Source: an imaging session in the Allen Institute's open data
# VIP interneurons that surge on moderate runs and seldom on sprints

VIP interneurons are known as the cells of visual cortex that switch on when a mouse runs. In this mouse they did, but the fastest runs were among the worst at recruiting them. While the mouse watched pictures, activity was highest at about 20 cm/s and only half as high at 50 cm/s, though still above rest. A few cells did the reverse of the rule, brightening when a sprint ended and shutting down when the next began.

The same population held a second surprise. The mouse was in its second session with a new set of pictures, so they were neither novel nor well known. VIP cells in primary visual cortex (V1) mostly rose with each picture, especially during running, as they are known to do for novel images. At the same moments, about half the VIP cells in the neighbouring lateromedial area (LM) fell with each picture and climbed in the gaps, as they are known to do for familiar ones.

## The circuit and the experiment

VIP cells, named for the vasoactive intestinal peptide they make, are inhibitory neurons whose main targets are other inhibitory neurons. They suppress somatostatin cells, which inhibit the dendrites of pyramidal cells, and somatostatin cells suppress them in return. Modelling suggests that this rivalry sets the gain of the cortex (Millman et al., 2020, eLife). VIP cells also carry fast receptors for acetylcholine, which links them to the animal's state. All this comes from other work. Only VIP cells were visible here, so every mechanism offered below is an inference.

The Allen Institute imaged calcium in an adult male mouse for 75 minutes, about 11 times a second. Of 87 usable cells, 59 lay in V1 at depths of 75, 152 and 223 µm, and 28 lay in LM at 217 and 300 µm. Activity is given as percent brightening above a cell's baseline. An "event" is a detectable calcium transient, probably a burst of spikes.

For an hour, one of eight natural pictures flashed for 250 ms every 750 ms, and the mouse earned water by licking when the picture changed. There were 181 omissions, in which a flash was left out. Five minutes of grey screen came before and after, and ten showings of a short film ended the session.

The mouse split the hour in two. For 20 minutes it ran little, licked often and caught 42 of 67 changes. Then it all but quit, catching 3 of the next 223. It was not drowsy: its pupil widened by about a quarter, and it took to running in bouts.

## A quarter of all events fall in 3% of the time

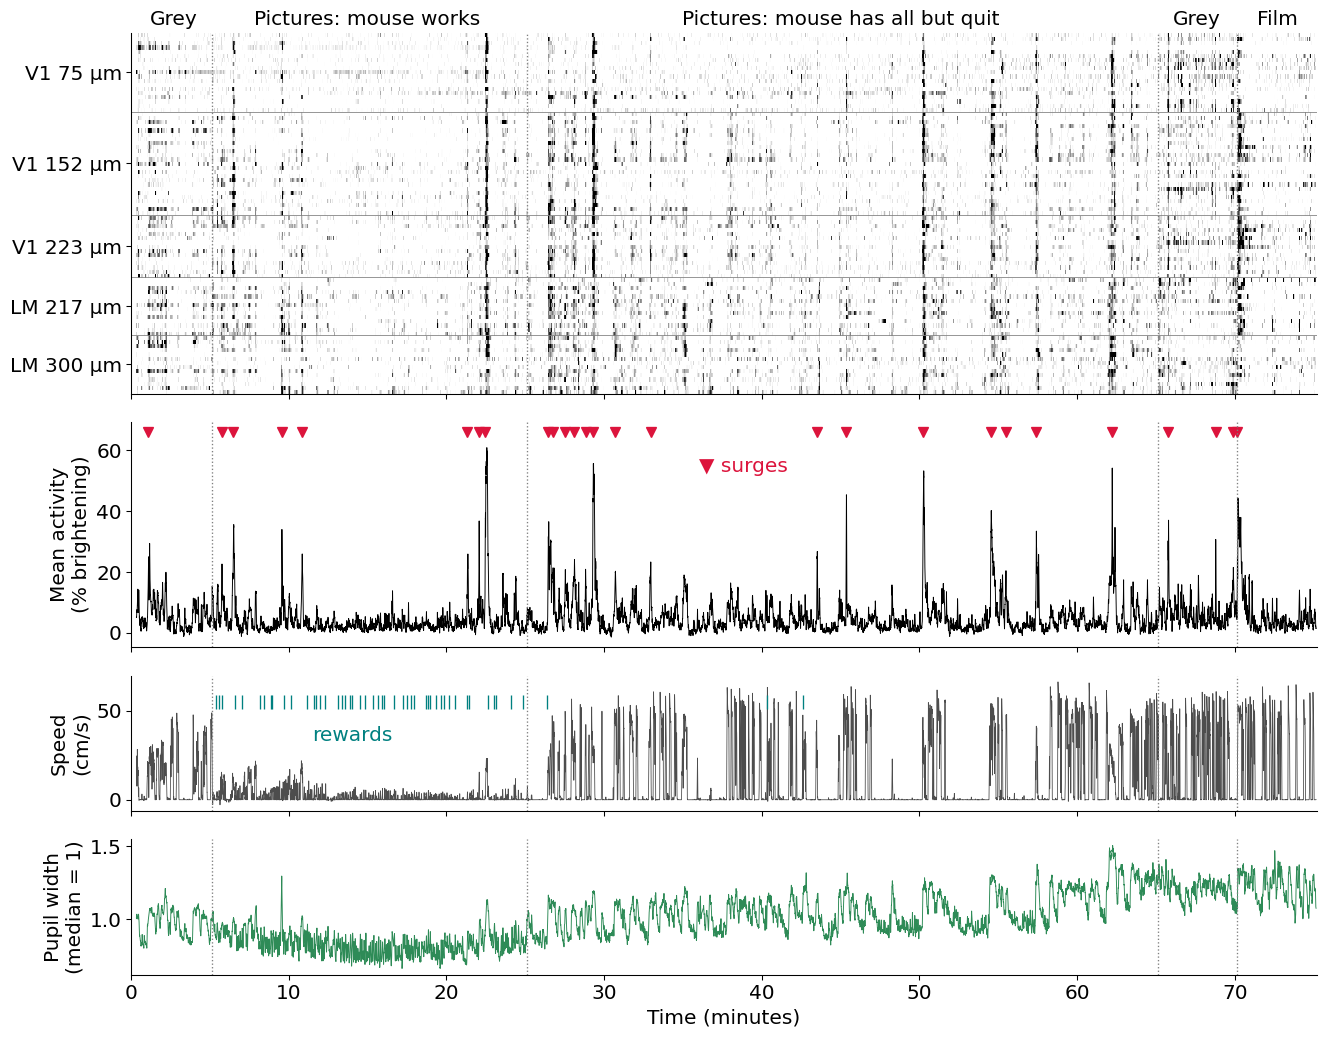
Each row at the top of the figure is one cell, darker when active. Most cells were quiet most of the time. The median cell produced 2.3 events a minute, with a range from 0.16 to 24 that partly reflects how bright the cells were. The nine busiest supplied 42% of all events. Events came in clusters, some perhaps single long transients. In the median cell, 32% of intervals were shorter than a second, against 4% expected from random timing.

The quiet was broken by 27 surges, episodes in which the average of all cells exceeded 20% brightening. They lasted a median of 2.6 s and at most 18 s. Together they filled 3.2% of the session and held 25% of its events. With the cells' records shifted in time against one another, the average never reached surge level, and the busiest 3.2% of the time held only 7% of events.

At the peak of a typical surge 48% of cells were active, against about 1% at an ordinary moment. In 24 surges, more than a fifth of the cells in each area joined in. Cells had almost no fixed order of joining (mean correlation between surges, 0.05), and neither area consistently led.

Running accompanied 25 of the 27 surges, where chance would give about half. Yet only 24 of the session's 137 runs reached surge level. Movement seems to permit a surge without being enough to cause one. A shared input, perhaps acetylcholine, would explain why two areas rise together. The rivalry with somatostatin cells could make the rise abrupt, because VIP cells that gain the upper hand remove their own inhibition.

## Moderate runs recruit more than fast runs

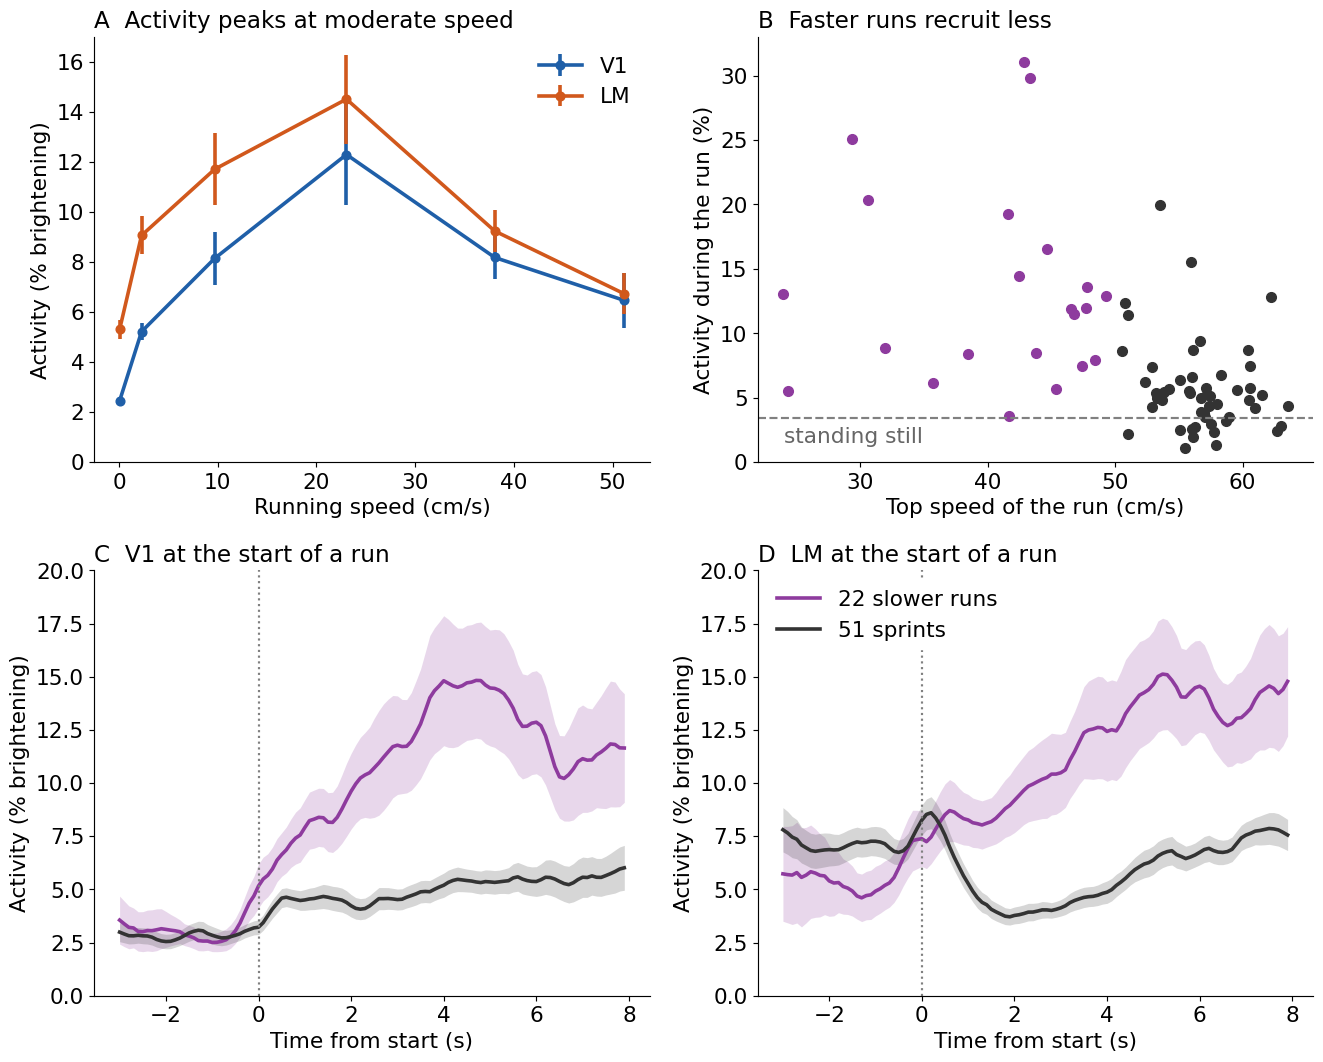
Taken simply as running against rest, the cells behaved as expected. Running raised activity in 64 of 87 cells and lowered it in three, all in LM. The median cell went from 1.0 to 4.2 events a minute. Earlier work likewise found almost exclusively positive correlations between VIP activity and speed (Dipoppa et al., 2018, Neuron).

The relation to speed, however, was a hill (panel A; bars and bands in the figures are standard errors). In the last 40 minutes of pictures, activity averaged 3.4% at rest, 13.0% at 15–30 cm/s and 6.6% above 45 cm/s. Of the 87 cells, 85 were more active at the moderate speed than at the high one. Across the 73 runs in this period, higher top speed went with lower activity (rank correlation −0.56; panel B). "Sprints", the 51 runs that reached 50 cm/s, gave a median of 5.2%. The 22 slower runs, which typically reached 43 cm/s, gave 11.9%. About half of them held a surge, against fewer than one sprint in ten.

The pupil was equally wide at moderate and high speed. The correlation remained at −0.46 after allowing for time in the session, run length, preceding rest, pupil dilation, gaze and sideways movement of the brain. Without the surges the hill was lower but still present, at 3.3%, 8.2% and 5.6%. It also appeared on the opening grey screen, but not during the film or on the closing grey screen, where running did not raise activity at all.

The kind of run mattered more than the speed of the moment. At the same 15–30 cm/s, activity was 18% within slower runs and only 7% within sprints. The seven runs that followed more than a minute of rest were both slowish and very effective, with a median of 19%. And the longest surge of the session came during a sprint, as the film began. My guess is that VIP cells follow a change of state, such as becoming alert or starting to explore, and that a routine sprint involves little such change. Speed and pupil together predicted only 40% of the variation in population activity in held-out stretches of the hour.

## A few LM cells switch off for sprints and on in the pauses

Slower runs raised activity in both areas over several seconds (panels C and D). Between one and three seconds after the start, 37 cells had reliably risen and four had fallen. At the start of sprints, 20 cells brightened and 22 dimmed. V1 on average rose slightly, from 2.9% to about 4.5%. LM fell in 42 of 51 sprints, on average from 7.1% to 4.1%, and its event rate went from about 5 to 1.6 per cell per minute.

Four cells supplied nearly 90% of LM's net drop, falling from 23% to 5%. The other 24, on average, barely moved. The same four brightened most when a sprint ended. Within a few seconds of stopping, LM rose from 6% to 10%, while V1 fell from 6% to 3.5%. The next sprint typically came 11 s later and caught LM still raised. After more than 20 s of rest LM settled at 2.8%, so sprints did not take the area below its settled level.

The drop was more than leftover activity fading. At the same point in pauses that no sprint interrupted, LM slipped only from 6.4% to 5.9%. The drop recurred on the closing grey screen, where V1 fell too, but not during the film. A sprint could also shift cells out of focus, and the dimmest level of the falling cells was about 0.8% lower at high speed. That could explain much of the 1.2% drop in V1's falling cells, half of the 22, but not the large falls in LM.

Something therefore seems to inhibit these few cells, or withdraw their drive, for the length of a sprint. Somatostatin cells are a candidate, because running can excite them too (Dipoppa et al., 2018).

## V1 rises with the picture and LM rises between pictures

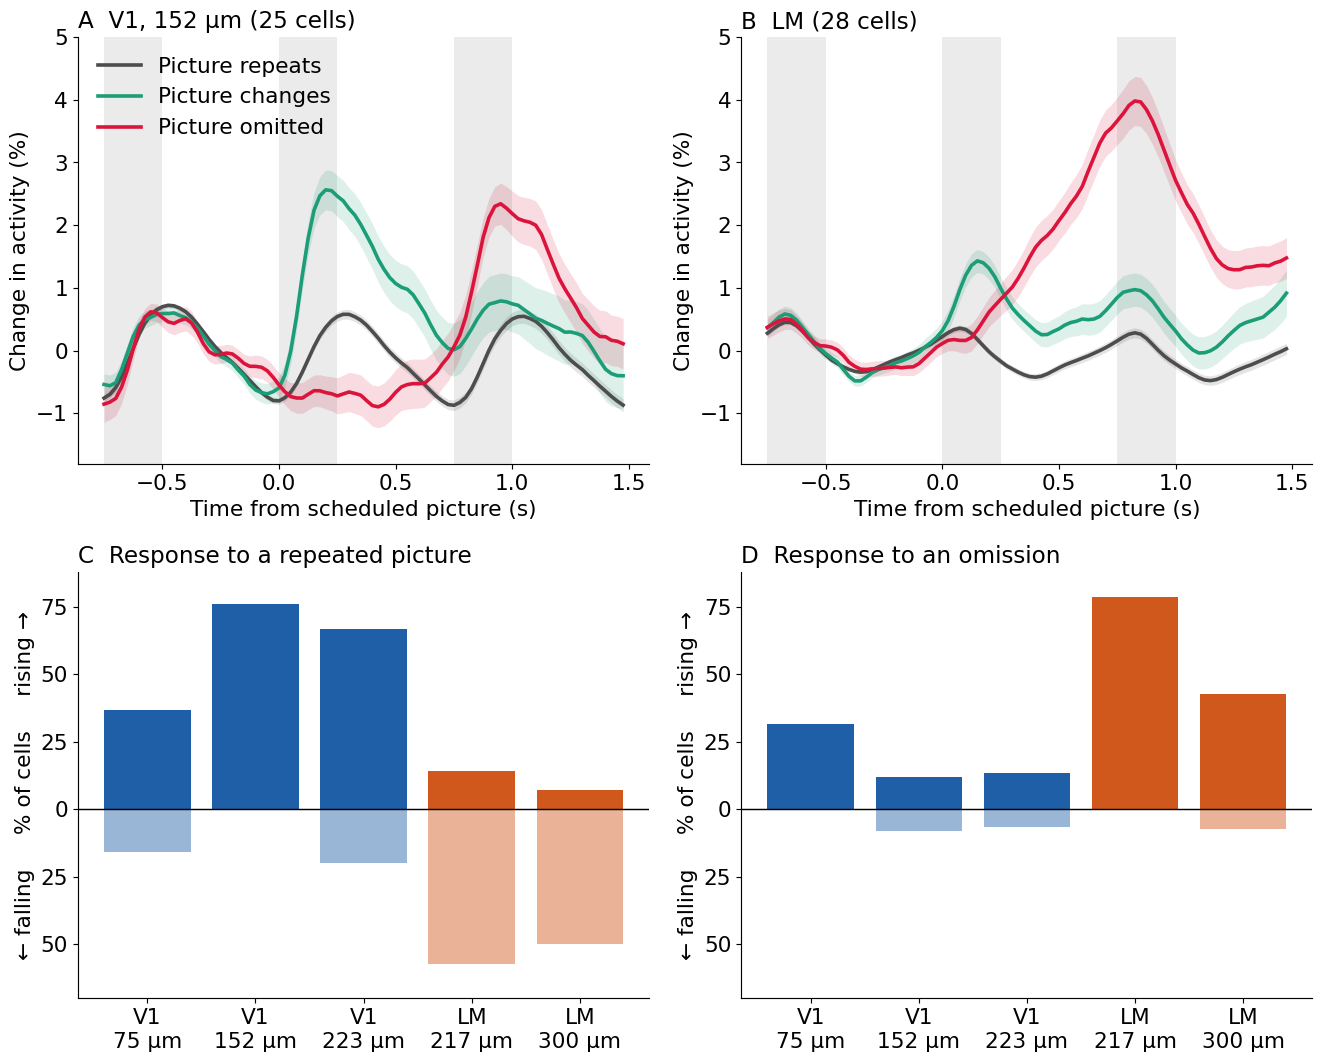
The grey bands mark the scheduled flashes, and panel A shows V1's most responsive depth. A repeated picture raised activity in 36 of 59 V1 cells and lowered it in six. In LM it raised three of 28 cells and lowered 15 (panel C). These swings were small, 1–2% on average, but were measured over about 4,000 flashes.

The two groups took turns. The rising V1 cells peaked 0.30 s after picture onset. Most peaked between 0.21 and 0.39 s, in an order that was moderately stable across separate sets of flashes (correlation 0.58). The falling LM cells climbed during the grey interval, peaked 0.05 s after picture onset and reached their low at 0.40 s. Light leaking from the screen would not give opposite signs in the two areas.

At about 220 µm, pictures raised 10 of 15 V1 cells and 2 of 14 LM cells, but this contrast owed much to running. With the mouse still, the V1 cells at that depth were about evenly divided. Across V1, 19 then rose and ten fell, and most of the risers lay at 152 µm, a depth not sampled in LM. LM remained one-sided, with one rising and 15 falling. The picture mattered too: V1's best raised 33 of its cells, whereas its worst raised two and lowered 15.

Garrett et al. (2020, eLife) showed that novel images drive VIP cells, whereas familiar images suppress them and leave them to ramp up between flashes. With familiar images, Najafi et al. (2025, iScience) found no significant difference between V1 and LM. Here both patterns ran at once. Each picture probably delivers both excitation and somatostatin-cell inhibition to VIP cells, with experience tipping the balance towards inhibition. It may tip earlier in LM. One session cannot show that, and the two imaged patches may simply have viewed different parts of the pictures.

## A missing picture lets the ramp run on

When a flash was omitted, LM kept climbing (panel B). Seventeen of its 28 cells rose reliably, against 11 of 59 in V1. The mean rise was 3.3% in LM, half of it from three cells, and 0.6% in V1. At matched depth the counts were 11 of 14 and 2 of 15. Six of the 11 ramping V1 cells lay in the shallowest plane, at 75 µm.

Individual cells typically reached half their rise about half a second after the missing picture was due. LM peaked at about 0.82 s, just after the next picture arrived, and had lost half its rise by 1.1 s. The ramp was as large with the mouse still (3.5%), so it does not come from a change in running. As a single-trial signal it was weak: only 24% of omissions lifted LM beyond the range of 95% of ordinary flashes.

Cells that pictures suppress were the likeliest to ramp. Fourteen of 21 did so, against four of 39 picture-driven cells. The simplest account is release from inhibition: each picture pushes these cells down, and without one they go on recovering. Electrical recordings from visual cortex in the same task support this, showing firing that ramps through an omission without a break (Nitzan and Buzsáki, 2025, Science Advances). Nothing here requires a prediction-error signal, or rules one out.

With the mouse still, the omission response grew in both areas as the hour passed. V1 went from 0.1% in the first 20 minutes to 1.4% afterwards, and LM from 2.4% to 4.2%. Growing familiarity could do this, but so could the change in the mouse's state.

## Neighbouring cells share favourite pictures, and running amplifies them

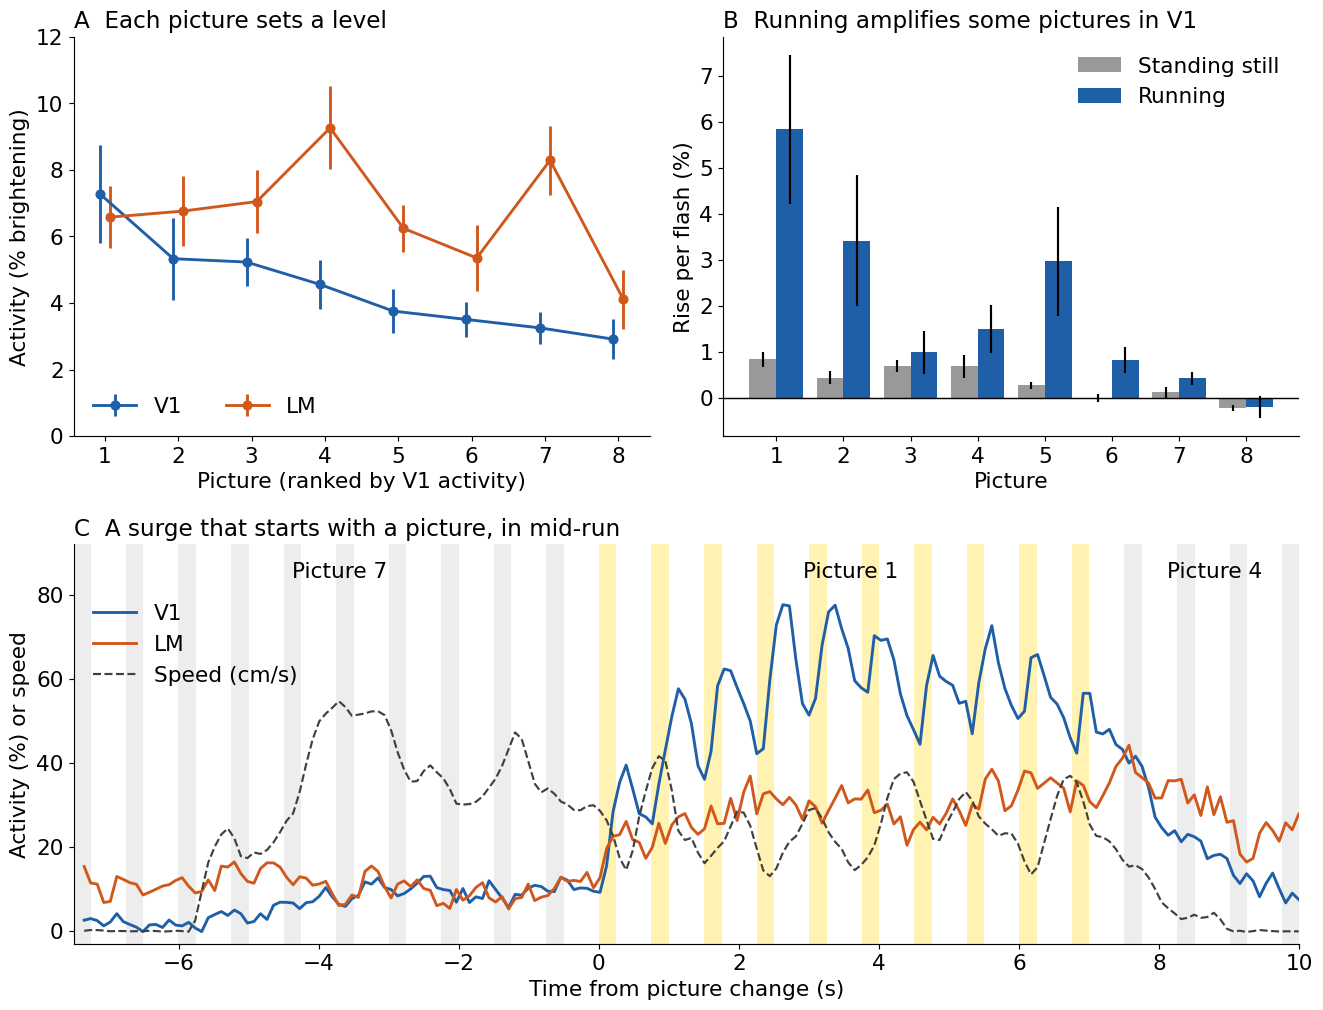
These cells carried more than a general state signal. Activity depended on which picture was being repeated in 57 of 87 cells, including 34 of 40 in the two deeper V1 planes and 22 of 28 in LM, but few of the 19 dim cells at 75 µm. From a held-out series of flashes, typically nine seconds long, the population identified the picture 78% of the time. Chance is 12.5%, and running and pupil did no better than chance.

Preferences were shared locally (panel A). Selective cells resembled each other in their picture preferences within V1 (mean correlation 0.37) and within LM (0.24), but not between the areas (0.00). Most of the resemblance survived a generous allowance for stray light from the surrounding tissue. LM's second-best picture was V1's second-worst, although one picture came last in both. VIP cells probably pool input from many nearby excitatory cells, and so report how well a picture suits their patch of cortex.

Running magnified the response (panel B). In the 36 picture-driven V1 cells, the rise per flash grew from 0.35% at rest to 1.9% during running, and 35 of them showed an increase. The increase held at matched gaze positions. Much of it came from surges, without which the running value was about 1%. The best picture's response grew from 0.8% to 5.8%, while the worst picture drew no rise in either state.

Panel C shows state and picture coinciding. The mouse had been running for almost six seconds, with V1 at 8%, when V1's favourite picture appeared. The mouse slowed somewhat, and V1 climbed flash by flash to average 56%. This is a chosen example, and most of the 22 surges during the pictures began seconds away from any change. It suggests that running brings VIP cells near threshold, where the right picture can set off the whole local population.

## The response to a change outlasts the mouse's interest

A changed picture briefly excited both areas, even LM. The early response rose from 0.3% to 1.4% in V1 and from −0.1% to about 1% in LM. Twenty-two cells showed a reliable increase and none a decrease. The extra response was gone by the next flash.

It did not depend on the mouse licking. It measured 0.9 ± 0.4% on the 45 changes the mouse caught and 1.0 ± 0.2% on the 220 it ignored after quitting, and the two stayed close with the mouse still. Running roughly doubled it. LM's omission ramp also survived, averaging 3.2% while the mouse worked and 3.4% afterwards, running included. Both therefore look like products of stimulus history, scaled by the animal's state. A changed picture probably arrives through inputs that have not yet adapted.

Water added little to licking. LM rose by about 2% after the 50 rewards, much as it did after unrewarded licks, and V1 on average did not rise. By contrast, most VIP cells across the cortex respond to reward in mice learning an auditory task (Szadai et al., 2022, eLife). The start of the film was far more potent. V1 averaged 26% during the first showing, 8% during the second and 2–5% thereafter, although the mouse also ran most at first.

## What this session adds

In this mouse, VIP cells combined a small, regular signal tied to the pictures with a large, rare one tied to state. The small signal differed between the two imaged patches in both sign and picture preference. The large one was shared, and the fastest runs seldom brought it. If these cells release pyramidal cells from inhibition, as other work indicates, then the strongest release came in a few dozen episodes of some seconds each.

This is one animal, with one patch of cortex per area, and its sprints were self-chosen. Calcium imaging also misses sparse spiking, most of all in dim cells. Recording somatostatin cells or acetylcholine during slow and fast runs would show whether sprints add inhibition or simply fail to add drive.

